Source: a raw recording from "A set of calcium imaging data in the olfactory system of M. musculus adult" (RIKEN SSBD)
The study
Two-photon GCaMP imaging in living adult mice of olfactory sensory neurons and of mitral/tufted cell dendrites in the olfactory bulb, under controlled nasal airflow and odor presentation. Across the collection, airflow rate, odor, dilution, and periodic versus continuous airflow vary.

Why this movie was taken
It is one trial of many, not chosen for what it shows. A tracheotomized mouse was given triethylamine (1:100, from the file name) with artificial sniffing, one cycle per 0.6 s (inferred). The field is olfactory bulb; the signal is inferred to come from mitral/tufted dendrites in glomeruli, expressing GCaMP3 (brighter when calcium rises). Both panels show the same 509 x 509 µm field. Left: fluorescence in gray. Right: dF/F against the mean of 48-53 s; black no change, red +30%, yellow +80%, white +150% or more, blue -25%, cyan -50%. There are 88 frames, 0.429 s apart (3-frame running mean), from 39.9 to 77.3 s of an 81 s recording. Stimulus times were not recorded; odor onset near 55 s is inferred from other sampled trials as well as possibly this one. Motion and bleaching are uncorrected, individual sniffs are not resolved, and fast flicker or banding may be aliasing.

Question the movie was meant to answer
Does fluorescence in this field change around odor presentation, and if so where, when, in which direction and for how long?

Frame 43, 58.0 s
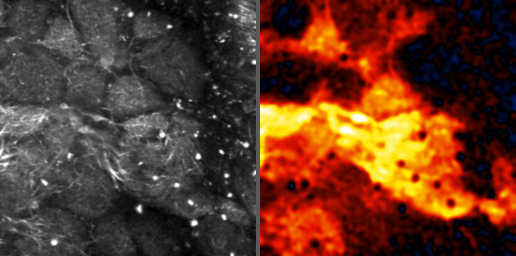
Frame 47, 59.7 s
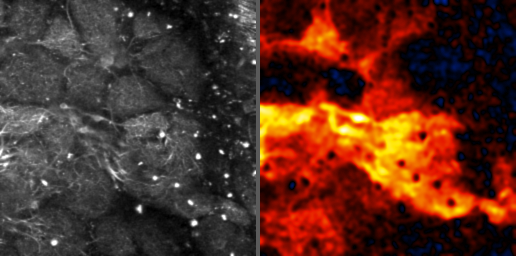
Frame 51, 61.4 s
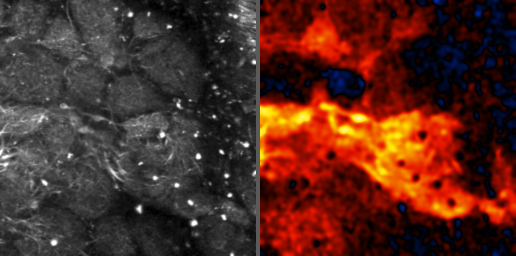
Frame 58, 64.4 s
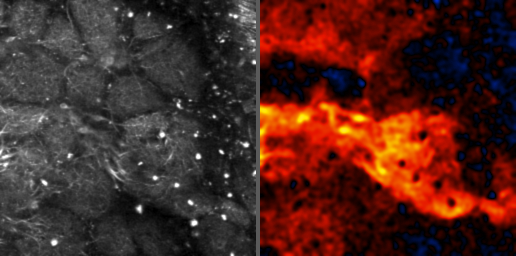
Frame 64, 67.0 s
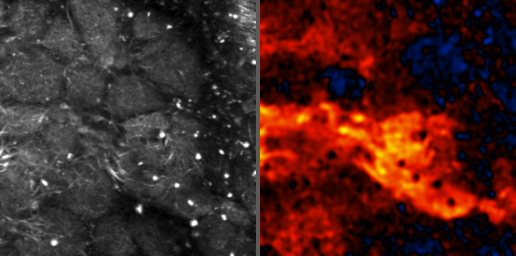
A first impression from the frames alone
One glomerulus switches from brief excitation to suppression that is deepest after odor offset and outlasts it by about 5 s. Seen: the round neighbour is raised at 56.2-56.7 s and below reference within its own outline from about 59 s. It is most uniformly and deeply below at 68.3-69.6 s, when the strong tufts have already fallen to near reference, and it recovers by about 73 s. Recovery argues against bleaching, and the sharp glomerular outline argues against movement. Inference: if inhibition simply followed the drive from strong glomeruli it should end with them. The after-odor maximum suggests slow inhibition (for example GABA-B or tonic interneuron firing), prolonged loss of sensory glutamate, or suppression that scattered light from active neighbours partly hid during the odor.

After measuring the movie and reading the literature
Glomerulus dims during odor, staying dim after it
In one trial, one of 17 smell-processing units measured in a mouse brain brightened briefly at odor onset, then fell below its resting level and stayed there for 3-4 seconds after the strongest units had mostly faded; its apparent deepening at odor end may be partly or wholly neighbours' light disappearing.

What cannot be tested comes first: there are no repeats, blanks, raw frames, input imaging or drugs. The finding is one glomerulus of 17 measured, in one trial.

A round glomerulus left of the small central one was excited at triethylamine onset (+54% at 56.7 s), but lost the response within about 2.5 s while odor evidently continued. It stayed slightly below rest (-3% overall, -6 to -7% in its core; only 7 of 18 core frames below -2 SD), then fell to -15% at 68.3-69.6 s as the strongest glomeruli collapsed, and was back at rest by 73 s. The dip fills the anatomical outline, covers 96% of core pixels, fades within 3-6 px outside, and is the deepest in the smoothed field. Drift, bleaching, running averaging and baseline choice do not produce it; a small axial shift is not wholly excluded. The description is confirmed.

The interpretation is only partly supported. The dip does outlast the main fall of the strongest tufts (half off 67.8 s; half recovery here 71.3 s). But the argument that inhibition should have ended with them is weak: a top-left glomerulus is at about its maximum (+29%) when this one is lowest, and others keep tails of 6-14%. Ordinary inhibition from these could suffice.

The deepening at odor end is also uncertain. The core drops 23 units; dark gaps beside it drop 22-27 and rings around it 24-35. Removing all the gap signal makes suppression flat through odor end. Against full unmasking, that needs nearly complete coupling, and direct scatter from the strong regions, bounded by the first odor frame, explains only about 60%. I put mostly unmasking at 55%.

Mechanism is inferred. Reduced resting glutamate drive is plausible: in the nearest paper opened, PMC8059884, suppressed M/T calcium often accompanied glutamate below baseline. That paper also found suppressed calcium almost never in glomeruli with excitatory input, which fits poorly with this glomerulus being first excited. GABA-B involvement is speculation.

Biphasic and suppressed glomeruli are already described, with odors of 2-4 s and scoring to 500 ms after odor. What remains as new is one example of a dip lasting seconds beyond a longer odor. The source paper could not be read. Repeat and blank trials with neuropil subtraction and input imaging would settle it.

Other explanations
1. Inhibition from glomeruli that are still active. For: top-left is maximal (+29%) when this one is lowest, and others have slow tails; ordinary inhibition would then need no slow receptor. Against: top-left is still +14% at 72-73.5 s when this glomerulus has nearly recovered; no causal test. About 25%.
2. Slow GABA-B or tonic-interneuron inhibition peaking after odor. For: outlasts the strong tufts' main fall. Against: deepening is sensitive to haze subtraction; rival 1 suffices; no drug test. About 15%.
3. Reduced or adapted sensory glutamate drive. For: first excited (+54%), collapsed by 59 s during odor; PMC8059884 finds suppressed M/T calcium often with glutamate below baseline. Against: no input imaging; in the same paper suppressed calcium almost never occurred in glomeruli with excitatory glutamate, and this glomerulus was first excited. About 45%.
4. Intrinsic post-burst silence. Against: the trough is about 12 s after the burst. Under 10%.
5. Spontaneous dip. For: one trial, 15 s baseline, +8.7% spontaneous rise at 53.7 s. Against: deepest pre-odor frame -4.3%, locked to odor end. About 10%.
6. Motion, focus, bleaching, blood. Against: checks. For: core texture correlation is 0.81 in the dip versus 0.94 before odor (0.85 during odor, 0.86-0.87 after), so a small local axial shift or blood absorption is not excluded. About 5%.

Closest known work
Nearest: PMC8059884 (opened in passages). Same: in vivo two-photon imaging of mouse M/T glomerular tufts with excitatory, suppressive and biphasic responses (glutamate imaging: 3.5% biphasic, 7.2% purely suppressed glomerulus-odor pairs); suppressed calcium is sparse and often accompanied by reduced glutamate. Differs: odor 2-4 s, suppression scored only to 500 ms after odor; no after-odor maximum in passages read. What is left as new: one example, in one trial, of a dip lasting seconds beyond a roughly 12 s odor.
PMC11908152 (opened in passages): excited and suppressed M/T glomeruli, suppression growing with excitation. Differs: awake, concentration series; no after-odor finding in passages read.
PMC6597857 (opened in passages): M/T suppression under artificial inhalation is rare in GCaMP6f and its detection depends on baseline activity. Differs: single inhalations, cells.
PMC3578271 (opened in passages): OFF and inhibited responses, but in juxtaglomerular neurons.
PMC3610170 (opened in passages): M/T glomerular dynamics with GCaMP2, including lateral spread of diffuse activity.
PMC8127944, PMC5890244 (opened in passages) and PMC4219419 (opened, no match to search words): nothing matching found.
PMC6474342 (Economo 2016): not in the open collection; known only as cited by others.

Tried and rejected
- Drift: 0.25 px or less, simulated effect 0.16% or less; rejected.
- Focus: whole-field sharpness ratio 1.009; core texture correlation falls to 0.81 in the dip versus 0.94 before odor, then 0.86-0.87; weakened but not fully rejected.
- Bleaching: signal recovers to +3-4%; rejected.
- Reference window: dip present with five baselines; rejected.
- Chance dip anywhere in field: pre-odor null weaker (-10.4% versus -15.5%); rejected only within a 15 s baseline.
- Three-frame running mean and excerpting: averaging blurs onset by about 1.3 s but cannot make a dip of about 5 s or shape it to one outline. The dF/F reference is 48-53 s, but the dip is in the grey panel too. The first 40 s are not shown, so earlier spontaneous dips cannot be counted.
- Haze: not rejected for the deepening; rejected as sole cause of the dip after odor, which stays at -12 to -17.5% with every coupling tried.
- The idea that inhibition should have ended with the strong tufts: rejected as an argument, because the top-left and other glomeruli were still active.

